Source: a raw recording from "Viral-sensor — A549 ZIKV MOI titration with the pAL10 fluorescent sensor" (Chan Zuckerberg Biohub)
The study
Live A549 human lung adenocarcinoma cells carrying the fluorescent Zika-virus sensor pAL10 were filmed on a Dragonfly confocal, either uninfected or infected with Zika virus at MOI 0.2, 1 or 5 (16 fields per condition, one well each).

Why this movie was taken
It is one MOI 1 field from this titration, part of a viral-sensor timelapse effort, and was not chosen for its content. Left: sensor fluorescence (white, GFP readout). Right: label-free phase of the same field, one plane. From general knowledge, not the record, such sensors are anchored in the endoplasmic reticulum and enter the nucleus once cut by the viral protease. Scale 0.412 µm per pixel; 100 frames, 30 min apart, 0 to 49.5 h after the first frame; time since infection is not recorded. Fluorescence is a projection that may not span the full cell depth, shown at fixed contrast with gamma 0.7; the brightest parts can saturate. No bleaching, drift or focus correction was added. Fields of one well can overlap, so they are not independent replicates.

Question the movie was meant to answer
Do the sensor's distribution and brightness, and the cells' appearance, change over time at MOI 1, and if so when and in which cells?

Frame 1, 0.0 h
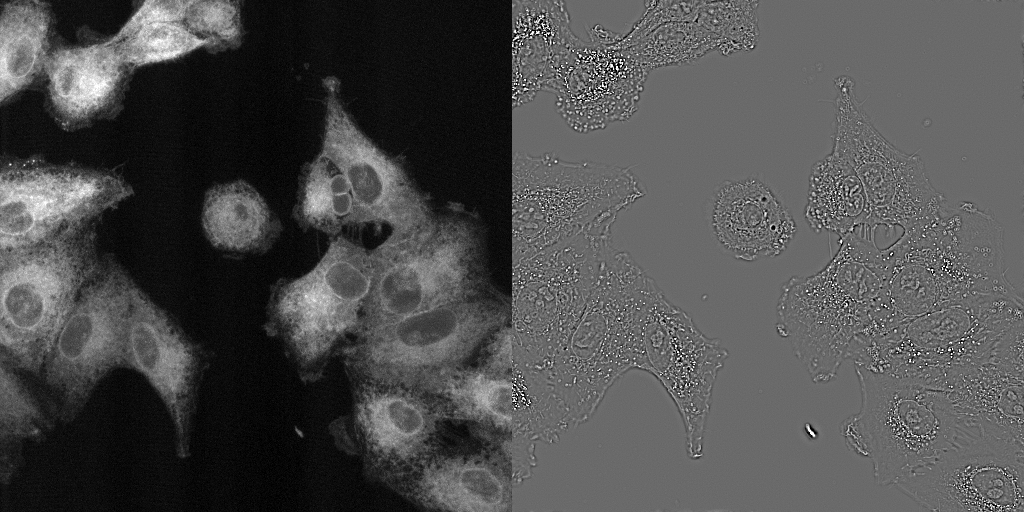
These A549 cells carry a Zika protease sensor whose intact form is probably held in the endoplasmic reticulum (ER). Zika replicates on ER membranes, where its NS2B-NS3 protease cuts the viral polyprotein. In sensors of this type, the same protease frees the fluorescent part to enter the nucleus, so nuclear signal reports viral protease activity inside a given cell. At MOI 1, Poisson statistics predict that roughly a third of cells escape the first round of infection, so responses may be staggered as virus spreads.

At this first time point most cells keep the sensor uncut, or nearly so: it fills a fine cytoplasmic meshwork, outlines the nuclear envelope, which is continuous with the ER, and leaves nuclei darker. Sensor level already differs between neighbours, probably reflecting expression and cell thickness, so each cell needs its own baseline. One cell by the gap holds two closely apposed nuclear profiles, either binucleate or lobed. The isolated, compact cell is the exception: its nucleus is poorly separated from the cytoplasm, with only a small dark spot, perhaps a nucleolus. That could mean early cleavage, or simply ER above and below the nucleus in a thicker cell. Otherwise the cells look healthy, spread and attached, with granules or droplets around their nuclei and fine protrusions at free edges.

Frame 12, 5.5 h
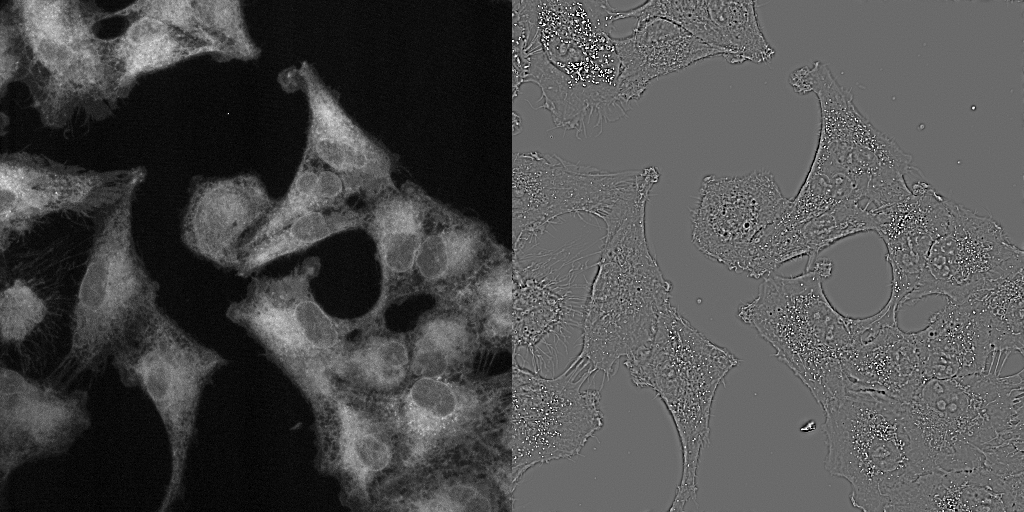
The culture is still proliferating and moving, with no clear sign of the viral protease in any cell. The pointed upper cell divides first: at 0.5 h it rounds on retraction fibres around an irregular sensor-free centre, probably condensed chromosomes, and by 1.5-2.5 h an extra outlined nucleus lies between it and the compact neighbour with paired nuclear profiles, which contracts and respreads alongside. The large cell with the elongated nucleus rounds by 3.5 h. Its nuclear outline gives way to a sensor-poor centre with a bar-like structure, consistent with nuclear envelope breakdown and a spindle, and by 4 h two adjoining cells flatten there. Its neighbour shows the same irregular dark centre at 4 h, and paired nuclei appear nearby by 5-5.5 h, so it probably divided too. A left-hand cell rounds by 5 h amid retraction fibres, perhaps entering mitosis; rounding alone should not be read as viral damage.

The isolated cell crawls into contact with the upper group. Its nucleus remains as bright as its cytoplasm, so early cleavage stays unresolved. Elsewhere nuclei stand out less in places, but none clearly outshines its cytoplasm, and thickness or focus could explain this.

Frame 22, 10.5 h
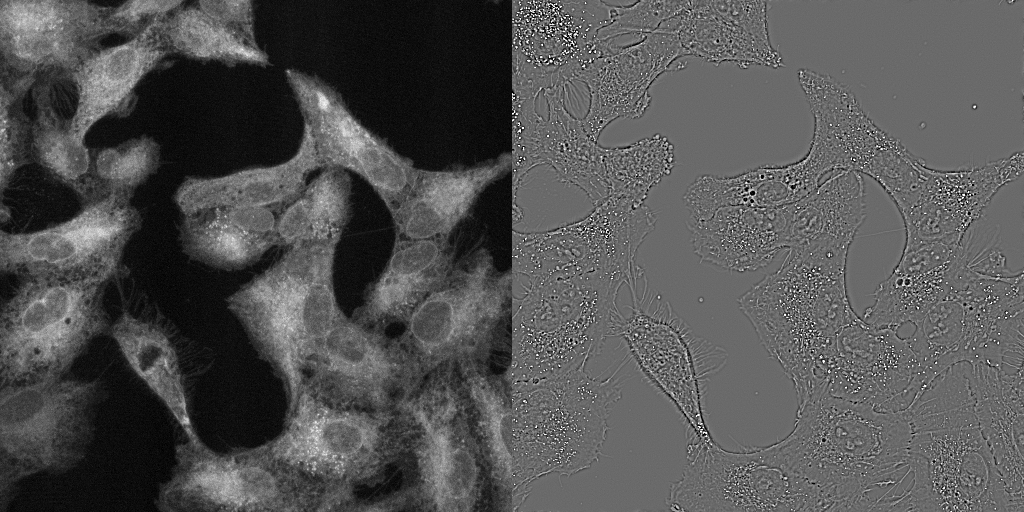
The culture is still cycling, and no nucleus clearly outshines its cytoplasm, so there is still no convincing sign of protease activity. The left-hand cell that was rounding appears to have divided, since two spread cells with clear nuclear outlines lie there by 7-8 h. The elongated cell beside it moves upward, flattens, then rounds on retraction fibres at 9.5 h with its nuclear outline gone. By 10.5 h two small cells with outlined nuclei occupy its place, so envelope breakdown, division and reassembly around the daughters took roughly an hour. The spindle-shaped cell below contracts between 9.5 and 10.5 h; its irregular sensor-free centre probably marks condensed chromosomes.

The formerly isolated cell, traceable by its droplets, has flattened against its neighbours. Its nucleus is now outlined and no brighter than its cytoplasm, which favours cell thickness over early cleavage. Bright sensor puncta persist beside nuclei in one clustered cell from about 8 h and in a lower cell from 9 h; these could be lysosomes or ER-derived aggregates, and do not by themselves show infection.

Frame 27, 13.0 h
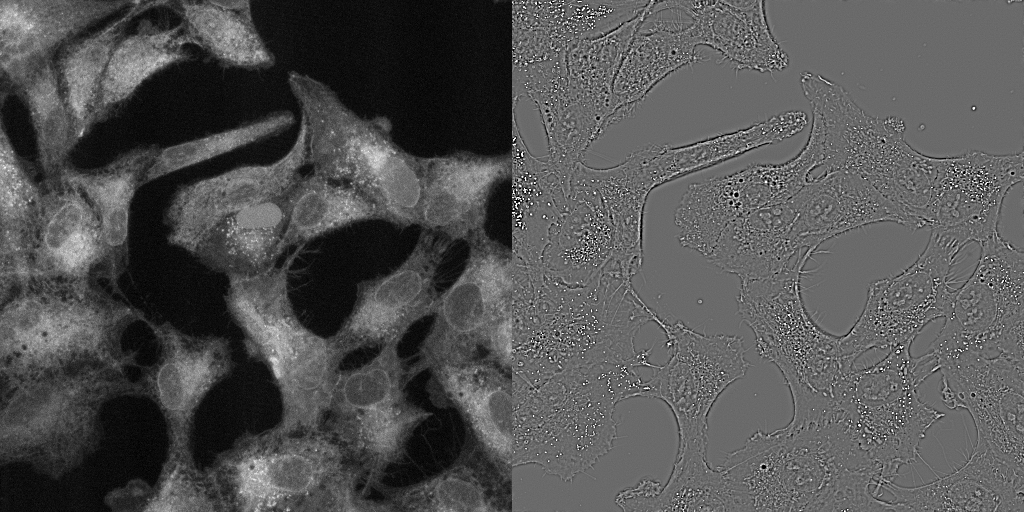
The first convincing sign of viral protease activity appears in the clustered cell that has carried sensor puncta since about 8 h. Its nucleus, already rather evenly filled at 10.5 h, brightens progressively from 11 h and by 13 h clearly outshines the dimming cytoplasm around it, where puncta remain. This opposite change suggests that cleavage is releasing sensor from the ER and the freed fluorescent part is accumulating in the nucleus. The cell stays spread and its nucleus remains sharply bounded, which argues against mitosis or rounding. It does not yet look damaged.

Most neighbours keep outlined, darker nuclei, as expected if infection is staggered. The upper cell ending in a point is a possible second responder: its nucleus now equals or slightly exceeds much of its cytoplasm, but bright perinuclear ER makes this uncertain.

The spindle-shaped cell divided by 11 h, confirming that its dark centre was mitotic. Its daughters separate: one moves up to the left-hand group, while the other spreads with an outlined nucleus. An elongated cell extends across the gap.

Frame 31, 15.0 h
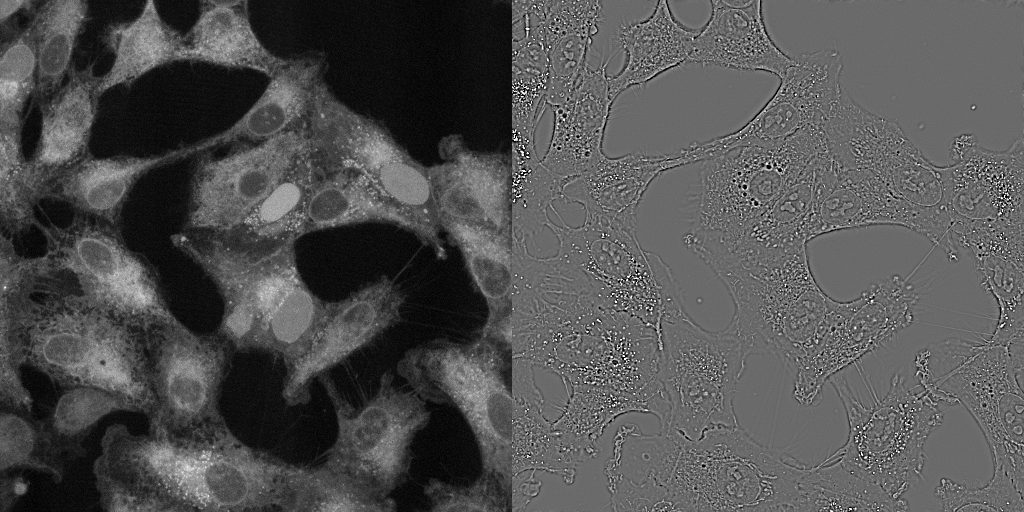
Viral protease activity is now evident in three adjoining cells and in a fourth at the left edge. The first responder's nucleus brightens further while its thin cytoplasm stays dim around the puncta. The pointed cell flagged at 13 h now looks like a true responder: its nucleus fills evenly, losing its distinct rim, and clearly stands out by 14.5-15 h. Its sister from the 0.5 h division, beside the first responder, still has a dark, outlined nucleus, so sharing a mother does not mean sharing an onset. The cell below follows fastest, its nucleus going from outlined at 13.5 h to filled by 14.5 h, although perinuclear sensor remains bright, so cleavage is probably incomplete. The left-edge nucleus goes from outlined at 14 h to evenly bright by 15 h. All stay spread. Zika usually needs many hours to complete a cycle, so onsets a few hours apart more likely reflect unequal kinetics after similar infection times than spread between them. Puncta accompany the responders, but the punctate lower cell keeps a darker nucleus, so puncta alone do not identify them.

Division continues: a flat lower-left cell rounds on retraction fibres at 14.5 h and two small cells lie there by 15 h.

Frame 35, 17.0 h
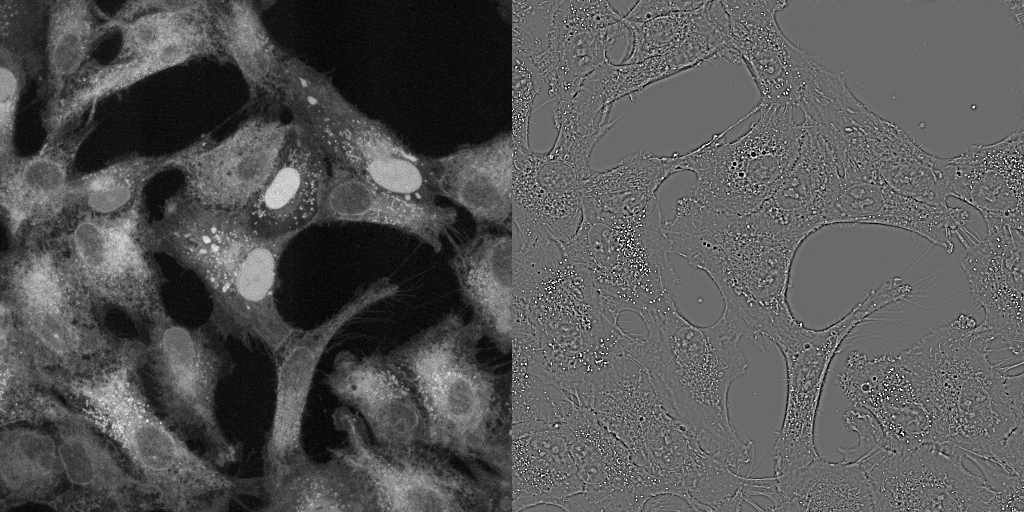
Sensor conversion advances in the three established central responders, and their remaining cytoplasmic sensor is reorganised. In the lower one, the perinuclear ER haze breaks into distinct puncta by 16-16.5 h, then larger bright bodies appear by 17 h as the nucleus brightens. The pointed cell also gains larger bodies, while the first responder mostly keeps small puncta in dim cytoplasm. Uncleaved sensor may be collecting in virus-remodelled ER, or lysosomes may be taking it up; the movie cannot separate these. All three stay spread.

Two more cells are joining. The nucleus of the cell beside the upper gap fills from 16 h, while a bright ER cap still sits against it, and by 17 h it exceeds much of its cytoplasm. A cell below the left gap changes in the same way over the same hour, although its nucleus is dimmer.

The heavily punctate lower cell still has a darker, outlined nucleus. The spindle-shaped cell, also unconverted, stretches downward to bridge the gap.

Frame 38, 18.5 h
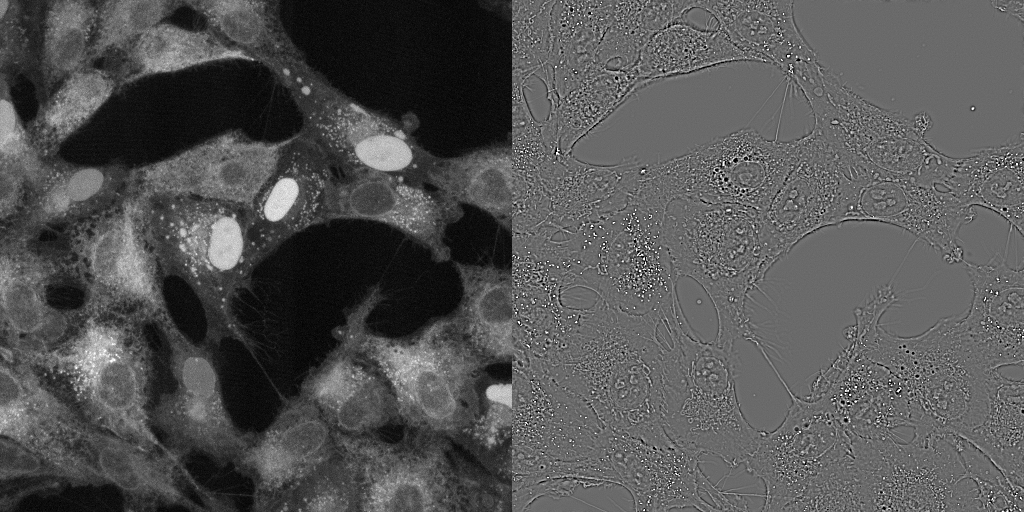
The viral protease has now converted most of the visible sensor in the leading cells, and both possible responders flagged at 17 h look real. In the cell below the left gap, the nucleus stays evenly filled as its surrounding ER signal fades to a small patch beside it. The cell beside the upper gap does the same. This opposite change favours cleavage over thickness or focus. Their nuclei remain dimmer than those of the first three, consistent with later onset or less sensor.

In the lower of those three, the nucleus brightens further while the large bodies shrink or disperse into smaller puncta by 18.5 h, so they were not a stable end point. Another strongly converted nucleus enters at the right edge from 18 h; its onset was not seen.

The heavily punctate cell still keeps an outlined, darker nucleus. The spindle-shaped cell, also unconverted, withdraws into the lower group, leaving the lower responder attached by a thin tether and retraction fibres. No responder has rounded up or detached.

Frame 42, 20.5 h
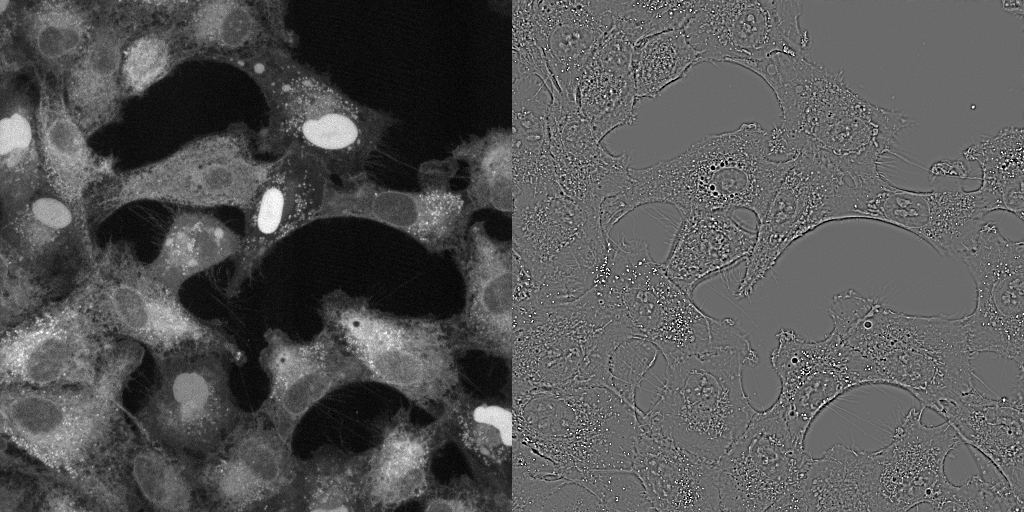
The lower of the three leading responders suddenly loses its nuclear compartment, in the manner of a cell entering mitosis. At 19 h its nucleus still holds cleaved sensor, but by 19.5 h it is dim inside a ragged rim while the surrounding cytoplasm turns evenly brighter. This opposite shift means freed sensor spread out as the nuclear envelope opened, rather than bleaching. Only afterwards does the cell retract onto fibres: its lower attachment is gone by 20 h and it is small by 20.5 h. Unconverted cells in this culture show the same order, nuclear outline lost and then contraction, when they divide, so mitotic envelope breakdown is the best reading; death cannot be excluded until daughters appear. The bright sensor bodies around the nucleus survive the change almost intact, so they lie outside the nucleus. A darker nucleus therefore no longer proves a cell unconverted.

The first responder and the pointed cell keep intact nuclei that brighten further, perhaps saturating, and the converted nucleus beside the upper gap also brightens. Unconverted cells still cycle: one at the lower right rounds around a sensor-poor centre at 19 h, and one along the upper gap rounds by 19.5 h and stays compact, with no daughters clear.

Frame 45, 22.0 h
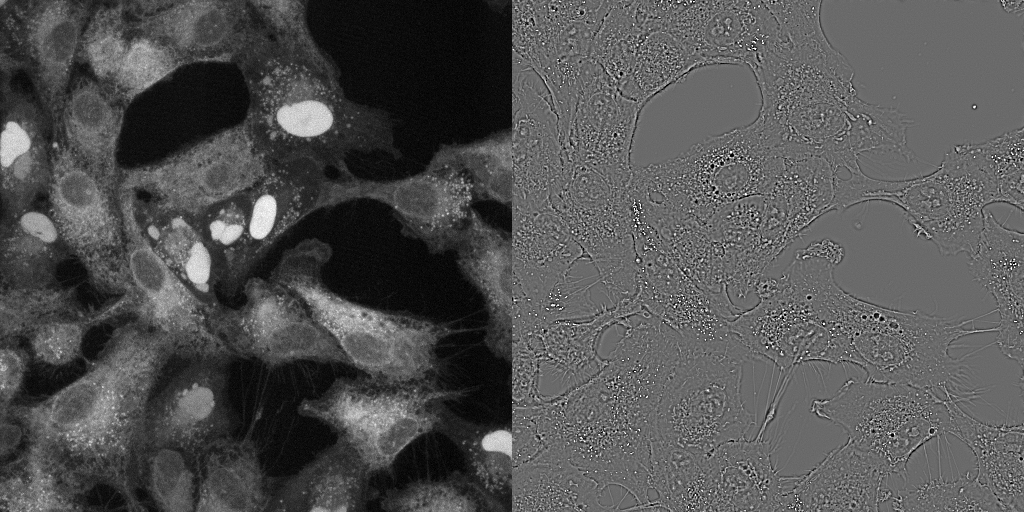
The converted cell that lost its nuclear compartment at 19.5 h completes its division. It separates into two cell bodies by 21 h, and by 21.5 h both have reformed nuclei that concentrate the sensor, brightening further by 22 h as their cytoplasm dims. Freed sensor that spread through the cell when the envelope opened is probably being re-imported once the envelopes seal, perhaps along with newly cleaved sensor. Viral protease activity has not blocked cytokinesis or nuclear import.

The upper daughter's nucleus is lobed, which may mean uneven segregation. The other has an oval nucleus with several separate bright bodies, 3-4 µm across. They could be micronuclei, but bodies of similar size and brightness already surrounded the mother's nucleus and lasted through mitosis, so inherited sensor aggregates are at least as likely. Envelope loss to reformation took about 2 h, against roughly 1 h in the earlier unconverted division. In HeLa and other cells, Zika causes extra centriolar foci and multipolar spindles [PMC5303270], but A549 cells also missegregate on their own.

The heavily punctate cell, still unconverted, rounds around a dark irregular centre at 21.5 h and two cells lie there by 22 h. The responder lower in the group, not seen to divide, gains small bright bodies along its nuclear margin, whose nature is unclear.

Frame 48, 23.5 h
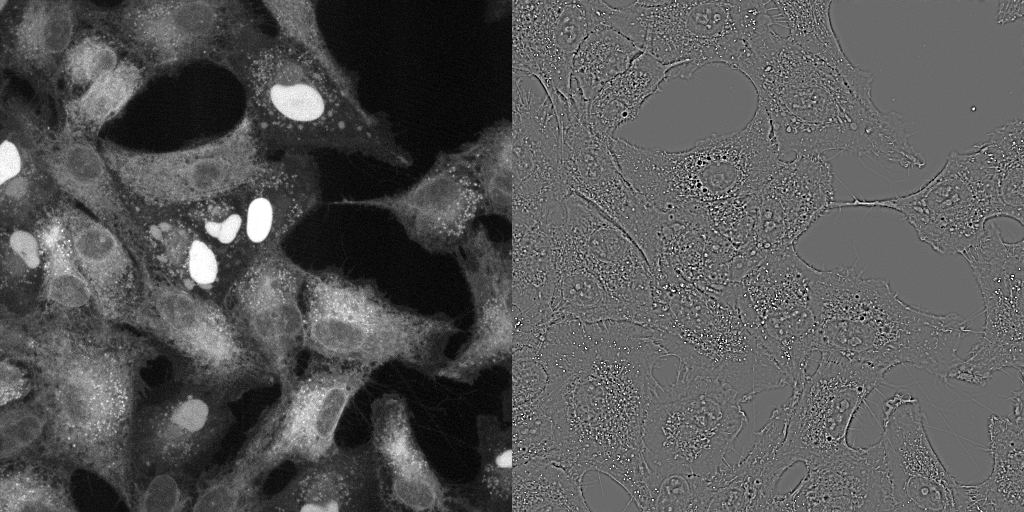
No new cell converts convincingly; the daughters of the converted division settle instead. In the lower daughter, the main nucleus stays bright and begins to flatten on one side, while the separate bodies beside it dim around a faint perinuclear haze of the kind its mother carried. If the bodies are micronuclei, their envelopes may be failing to hold freed sensor; if they are sensor aggregates, the protease or degradation may be consuming them, and leaving focus could add to the dimming. The upper daughter keeps a two-lobed nucleus. Both remain attached, so dividing while converted has not quickly killed them.

The lower responder loses the small bodies along its nuclear margin by 23.5 h, leaving a smoother, evenly filled nucleus; they were transient. The pointed cell, though fully converted, remains motile, narrowing its broad sheet into a long tip as its nucleus indents.

The unconverted central cells keep dark, outlined nuclei while they withdraw and re-extend lamellae within an hour, so motility persists. The bridging cell thins to a tether. Beside the upper gap, two small cells with outlined nuclei now support the division suspected at 20.5 h.

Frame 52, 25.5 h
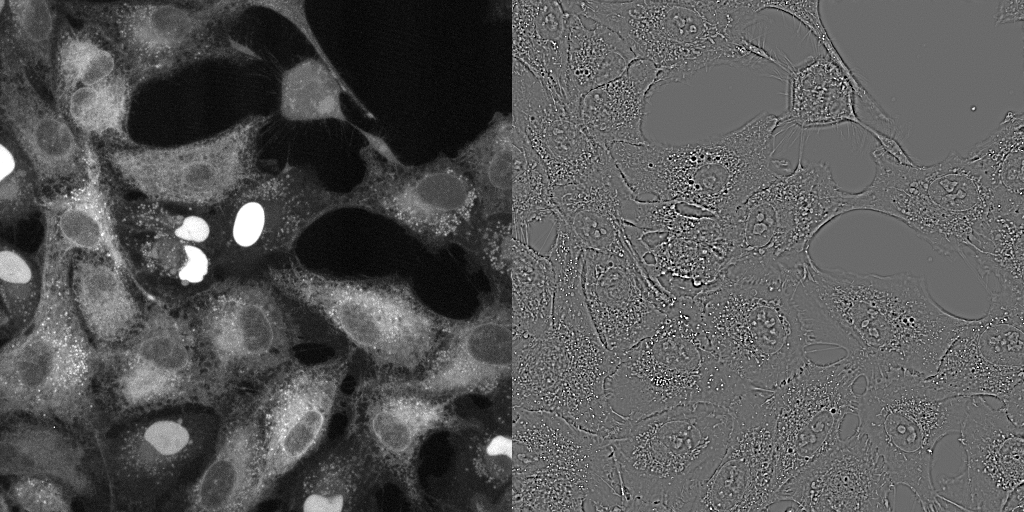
The pointed, converted cell abruptly loses its nuclear compartment as it enters what looks like mitosis. Its nucleus still concentrates freed sensor at 24.5 h, but by 25 h that signal has spread through a still-extended cytoplasm, so the nuclear envelope has opened. By 25.5 h the cell has contracted into a compact body held by retraction fibres. The other responder showed the same order before dividing. Neither chromosomes nor daughters are clear yet.

The two daughters of the earlier converted division stay attached and keep freed sensor in their nuclei. The lower one's nucleus becomes deeply indented by 24.5 h around a dim, rounded haze bordered by puncta. This is probably residual perinuclear ER rather than failed chromosomes, because its mother carried a similar haze beside the nucleus; in HeLa cells, Zika gathers ER into perinuclear replication compartments [PMC10754076], but nothing here labels one. Their phase texture coarsens and their edges sharpen by 25-25.5 h, perhaps from retraction or early cytopathic stress.

No new cell clearly converts; neighbours keep dark, outlined nuclei, and so do the heavily punctate cells.

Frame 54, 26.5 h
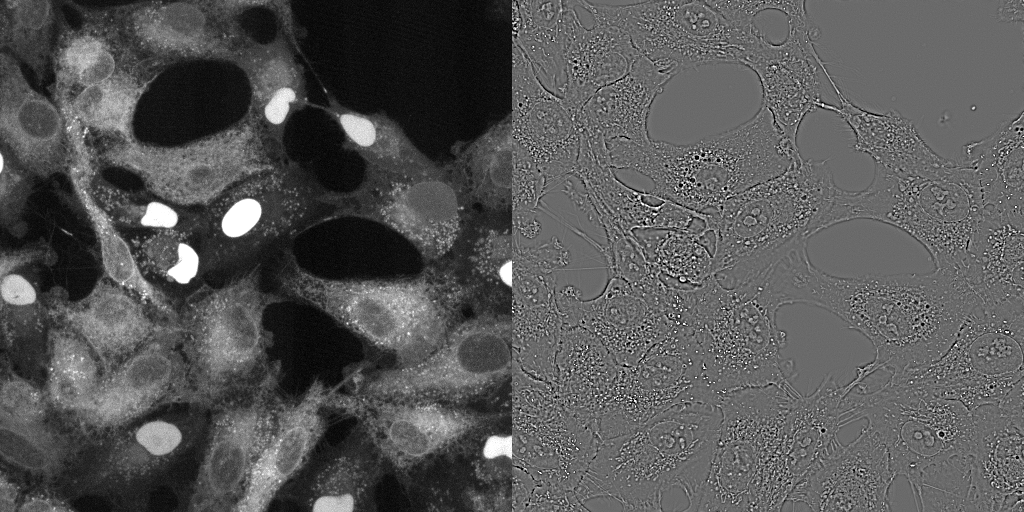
The pointed, converted cell completes mitosis. It splits into two cell bodies by 26 h, with the sensor still spread through both, and by 26.5 h each has a bright nucleus and dim cytoplasm. Rebuilt envelopes are probably re-importing sensor already freed by the viral protease. Envelope opening to reformation took about 1.5 h. One daughter nucleus is bent or bilobed and the other oval, with no obvious extra bodies. Active protease therefore does not prevent division, and such daughters are not new infections.

A possible new responder lies below the right-hand daughter: its nucleus fills and loses its rim as perinuclear sensor dims, though thickness could contribute. This is the sister of the pointed cell from the 0.5 h division, lagging it by about 12 h; sisters may have inherited unequal virus, or this one was infected later.

In the earlier converted division, the lower daughter's nucleus still cups the puncta-ringed haze, while the upper daughter starts to move away to the left. Among unconverted cells, a flat punctate cell at lower left contracts around a dark irregular centre at 26 h and lies there as two punctate cells by 26.5-27 h, so it divides. An elongated punctate cell above narrows, its nucleus still outlined.

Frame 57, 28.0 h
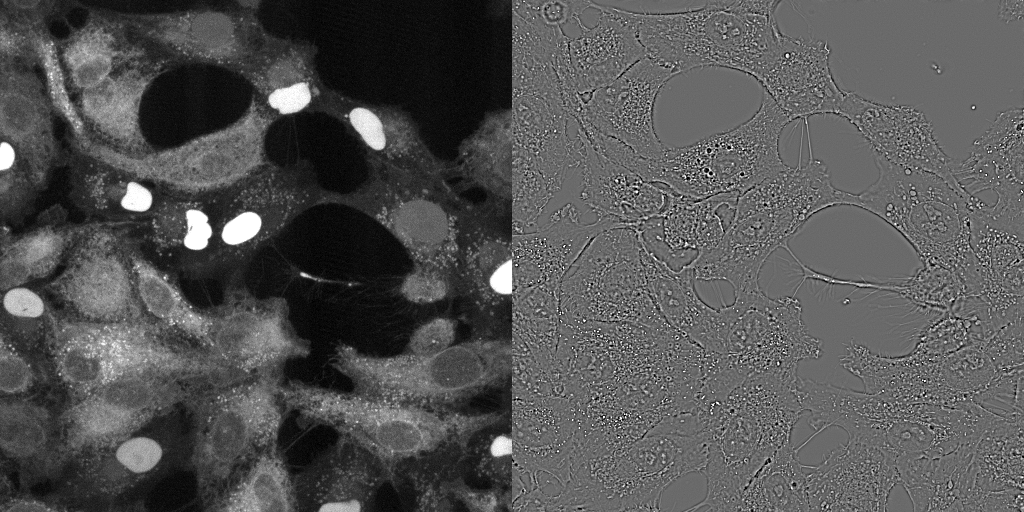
An unconverted cell completes mitosis while the viral protease marks at least one more infected cell. The droplet-rich cell below the central gap keeps an outlined nucleus until 27 h, then contracts by 27.5 h around an irregular sensor-poor centre, probably condensed chromosomes after nuclear envelope breakdown. By 28 h two small cell bodies occupy its place, neither yet with a clear nucleus. It leaves retraction fibres and a bright strand of membrane across the gap, which is not viral damage. Its bodies separate within an hour, but because its nuclei have not yet reformed, its timing cannot be set against the 1.5-2 h from envelope loss to reformation in the two converted cells.

The possible responder from 26.5 h now looks real: its nucleus stays evenly filled and stands out as its ER signal fades to puncta. A cell at the upper edge shows a similar, weaker change and may be next.

In the lower daughter of the first converted division, the cupped nucleus becomes strongly lobed by 28 h but still retains freed sensor, so its envelope is probably largely intact. Its sister keeps moving left, nucleus compact and bright.

